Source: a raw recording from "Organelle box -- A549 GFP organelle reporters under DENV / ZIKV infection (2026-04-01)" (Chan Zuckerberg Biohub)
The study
Live human A549 lung adenocarcinoma cells, each well carrying one GFP-tagged organelle marker (SEC61B, TOMM20, EEA1 or CLTA), were imaged uninfected or after dengue or Zika virus was added. For SEC61B there are 18 dengue fields (wells A3, A4), 17 Zika fields (A5, A6) and 18 uninfected fields (A1, A2).

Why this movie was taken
It is one field of the collection, from dengue well A4, not chosen for what it shows. Left: GFP-SEC61B, marking endoplasmic reticulum, as a maximum projection that may not span the cells' whole depth; gamma 0.7, fixed contrast, brightest parts can saturate. Right: one plane of label-free phase, reconstructed from brightfield. Spinning-disk confocal, 0.352 µm per pixel. Only four frames, at 0, 6, 12 and 18 h after the first; filming began a few hours after virus was added, exact delay and dose not given. No channel reports which cells are infected. Cells can move, divide or detach unseen between frames. Bleaching, drift and focus were not corrected. Fields of one well may overlap and are not independent replicates.

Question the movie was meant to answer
In a well given dengue virus, do the distribution and brightness of the ER marker, and the cells' shape and number, change over 18 h, and does any change differ from uninfected wells?

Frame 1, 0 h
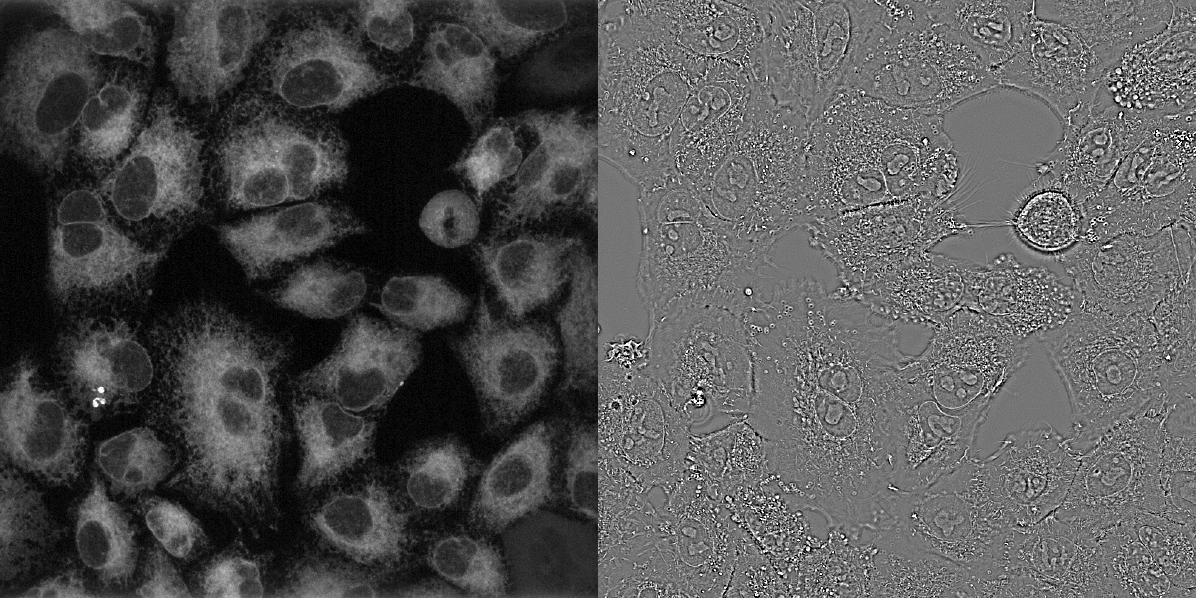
These A549 cells each carry one continuous endoplasmic reticulum, running from the nuclear envelope through dense perinuclear membrane into thin peripheral tubules. GFP-SEC61B marks it: SEC61B is the tail-anchored beta subunit of the Sec61 channel, through which ribosomes feed secretory and membrane proteins. Dengue depends on this organelle. In other work, its polyprotein is made and threaded at the ER, its RNA is copied in pockets of ER membrane, and new virions bud into the lumen. The experiment asks whether that use visibly reorganises the ER or costs the cells their shape or survival.

At this point, hours after virus was added, most cells look healthy. They are spread flat in a subconfluent layer, with marker-lined nuclei, nucleoli visible in phase and a lacy ER reaching toward their edges. Several look binucleate or have lobed nuclei. One rounded cell is probably in metaphase: its ER surrounds a narrow dark bar, likely the chromosome plate, and thin retraction fibres tie it to its surroundings. Marker level varies between cells, probably through expression and thickness. Some cells already have denser ER beside the nucleus, but flat-cell geometry alone can produce this, so nothing here identifies infection. The intense clump beside one cell coincides with refractile material, possibly debris or aggregated marker.

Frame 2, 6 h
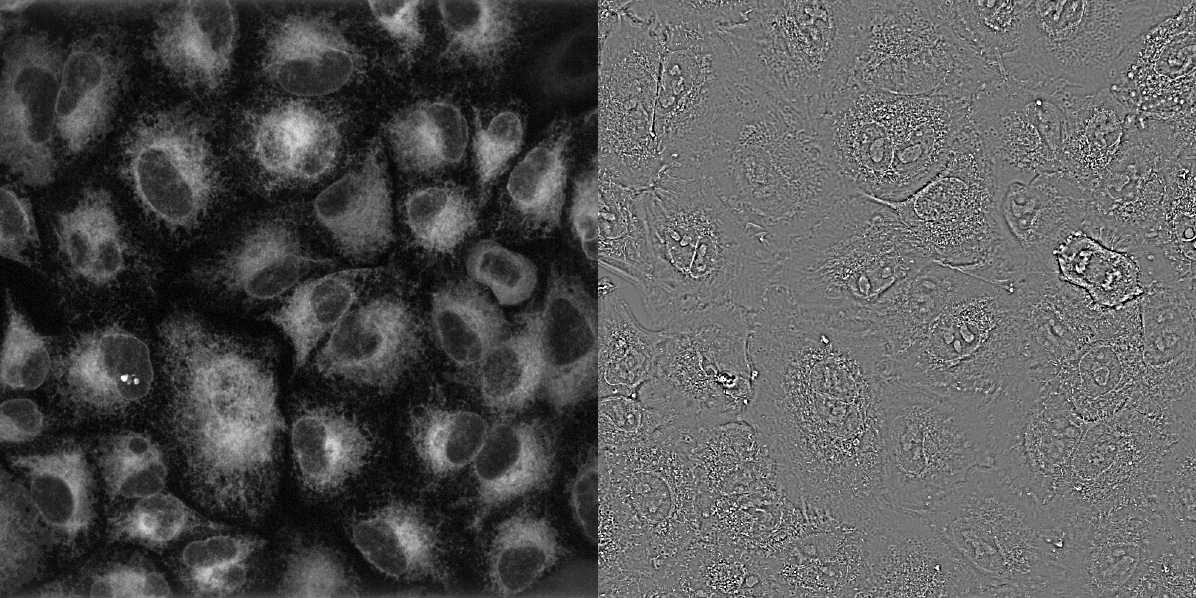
Over these 6 h the cells spread and migrated into the open ground. Thin ER tubules now extend through most of the earlier gaps, which fall from about 12% of the field to about 1%, and phase shows a nearly continuous sheet of cells. Junctions and lamellae evidently still work, and there is no obvious wave of death or detachment.

Within many cells, the SEC61B membrane has become more polarised: a brighter mass sits against one side of the nucleus, or between the two nuclei of a binucleate cell, and grades into a sparse peripheral lace. The gain is modest: bright ER regions go from about 2.0 to 2.2 times the ER 6–9 µm away. Two uninfected fields also spread but show no such rise, so flattening alone explains it poorly and early gathering of dengue replication membranes is possible. Yet one-sided ER is common in uninfected cells too, so no single cell can be called infected from it.

The layer is still dividing. A compact cell with ER wrapped around an elongated clear zone holds two separate chromosome-like masses in phase, about 11 µm apart, and its outline is slightly pinched on one side; it is probably in anaphase, when ER is kept out of the spindle. It is probably not the earlier metaphase-like cell, which lay some 26 µm away and would have had to stall for hours; that cell cannot be traced. The intense clump persists with its cell, now overlapping the nucleus, so loose debris is less likely.

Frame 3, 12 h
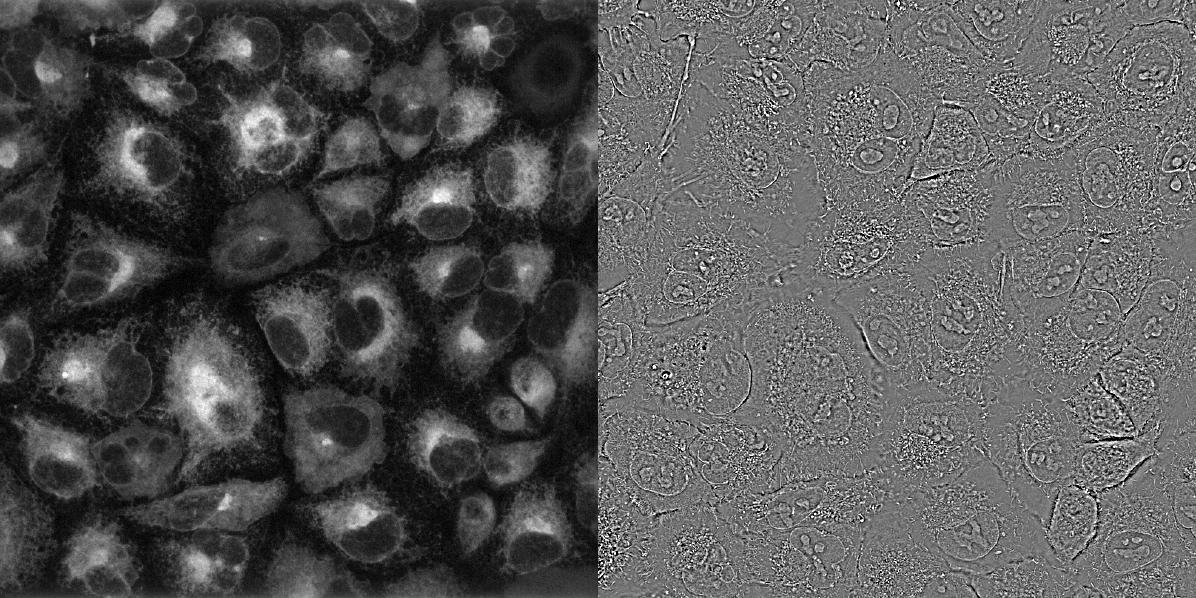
The ER is now reorganising in many of these cells. The broad perinuclear gradients of 6 h have condensed into brighter, better-defined SEC61B masses beside the nucleus: in about 29 of 41 bright ER regions the centre is at least 2.5 times brighter than the ER 6–9 µm away, against 10 of 32 at 6 h. In the binucleate cell, the mass forms a ring around a dimmer centre, perhaps the centrosome and Golgi region. Peripheral tubules remain sharply resolved, so defocus or simple flattening explains this less well. Two uninfected fields with the same marker show only 3 of 31 and 3 of 41 such regions at this time, so crowding or marker expression alone is also a poor explanation. In other work, dengue and Zika virus concentrate ER in large perinuclear replication compartments (PMC10754076); that is the likely cause here, although no cell is shown to be infected.

Several nuclei are lobed around the masses, and nucleolus-like bodies inside some lobes mark them as nuclear. Uninfected cells of this line also have lobed nuclei with ER in the hollow, so lobing by itself is not evidence of infection.

A few cells look different: their marker is a dim, smooth haze with little lace and a small bright juxtanuclear spot. These could be at another stage of infection, stressed, or simply low expressers.

The layer remains nearly continuous, without obvious mass detachment. Pairs of small neighbouring cells suggest continued division, though their parents cannot be traced.

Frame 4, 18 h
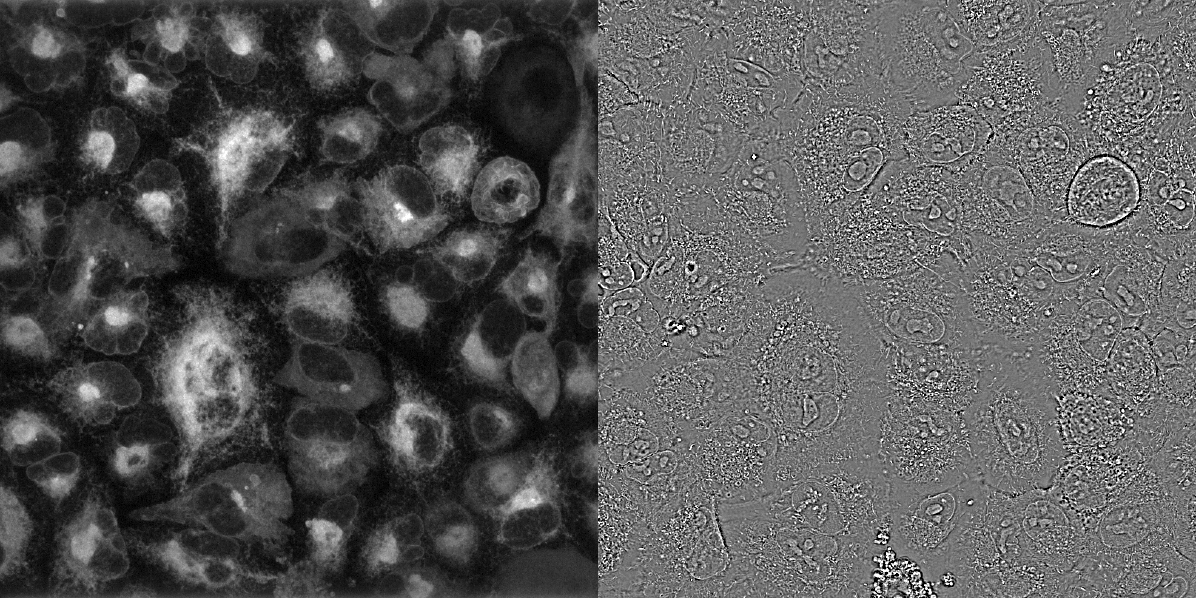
The ER has now condensed a little further in much of the layer. Many cells hold SEC61B in a compact, sharply bounded mass beside the nucleus, with only sparse lace outside it: bright regions are typically about 3.1 times the ER 6–9 µm away, up from 2.9 at 12 h, as that outer ER dims. The graded crescents of 6 and 12 h fit as earlier stages. Two uninfected fields carrying the same marker keep broad, lacy ER after the same 18 h (about 2.0), whereas two other dengue fields, one from a second well, form the same masses. Crowding and marker expression alone therefore do not explain them, and dengue replication membranes are the most likely cause; virus-induced stress could contribute.

Many nuclei curve or split into petal-like lobes around the masses, as though membrane, or the cytoskeleton gathering it, were pressing on the envelope. But multilobed nuclei are also common in the uninfected fields, so the masses may be settling into hollows that already existed.

The response is uneven. The dim, hazy cell near the centre stays hazy, making a brief transitional state less likely, while a binucleate cell that was lacy at 12 h may have become hazy, with a bright bar between its nuclei. One large cell keeps extensive ER; its main dark gaps match the two nuclei seen in phase, partly overlain by ER.

One cell has rounded up, its ER encircling a ring-like dark zone: probably mitosis, though early death is possible. A new granular cluster in phase is probably a dead cell's remains, but the layer largely survives.

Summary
The ER makes membrane and secretory proteins through Sec61 channels, and in other work dengue uses its membranes to replicate and assemble. At 0 h, these A549 cells were spread flat, with SEC61B-marked ER running from the nuclear envelope into peripheral lace; one cell was probably in metaphase. By 6 h the cells had covered most open ground, the ER in many was somewhat denser on one side of the nucleus, and another cell was probably in anaphase. By 12 h these gradients had condensed into bright juxtanuclear masses, while a few cells showed a dim, smooth marker haze. By 18 h compact masses were common, peripheral lace was often sparse, and many nuclei appeared petal-shaped around them. Two uninfected fields formed few such masses, so gathering of replication membranes beside the nucleus is the likeliest explanation, though no cell is known to be infected. Lobed nuclei occur without virus too. The layer survived, with a probable mitosis and one likely dead-cell cluster at 18 h.

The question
Yes for ER distribution, within limits. Bright ER regions at least 2.5 times brighter than the ER 6–9 µm away rose from 9 of 33 at 0 h to 10 of 32, 29 of 41 and 34 of 47. Two other dengue fields, from both wells, ended at 26 of 48 and 27 of 43; two uninfected fields, one per well, ended at 6 of 39 and 7 of 48, with no steady rise. One Zika field changed little (9 of 33). Similar perinuclear brightening was seen in dengue-infected but not uninfected cells in other work (PMC9640912). Total marker signal rose by about 20% here but by about 40–55% in the uninfected fields as cells filled them, and signal per cell-covered area changed little. The local brightening therefore mainly reflects redistribution, although thickness was not measured. Cells spread to close the gaps in this field, as they largely did in uninfected ones, and there is no mass loss; cells were not counted, and migration and division cannot be separated. Nuclear lobing is not specific to dengue wells; whether it is deeper there was not measured. With two wells per condition and no infection reporter, the link is to the dengue wells, not to proven infected cells.

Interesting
1. Petal-like dark lobes surround many ER masses at 12 and 18 h. Nucleolus-like bodies in several indicate nuclear lobes rather than vacuoles. Multilobed nuclei in uninfected fields suggest that the virus gathers ER into existing hollows, perhaps deepening them. The pattern is clear, the effect of virus on it unsure. DNA, lamin and centrosome labels with lobe counts in both conditions would test this. Other work disagrees on the cytoskeleton: short drug treatment did not stop flavivirus ER clusters moving (PMC10754076), yet Zika gathers actin, tubulin and vimentin around the nucleus (PMC10766649).

2. One nearly marker-negative cell near the field's edge, present throughout, keeps a smooth, rounded nucleus where it can be seen whole at 12 and 18 h. As lobing also occurs in uninfected marker-bearing cells, the marker or its clone might promote it. With one cell, confidence is low. Nuclear shape could be compared with marker level and viral-protein staining, and in untagged cells.

3. Hazy, dim cells, prominent at 12 and 18 h, lack the peripheral lace and often keep a small bright juxtanuclear spot. They are numerous by 18 h in a field of the other dengue well, while the two uninfected fields hold only isolated hazy cells, at least one perhaps mitotic. Their ER may have become sheet-like, or tagged protein may have left the membrane. The difference is clear, the cause unknown. A second ER marker, photobleaching and viral staining would separate these.

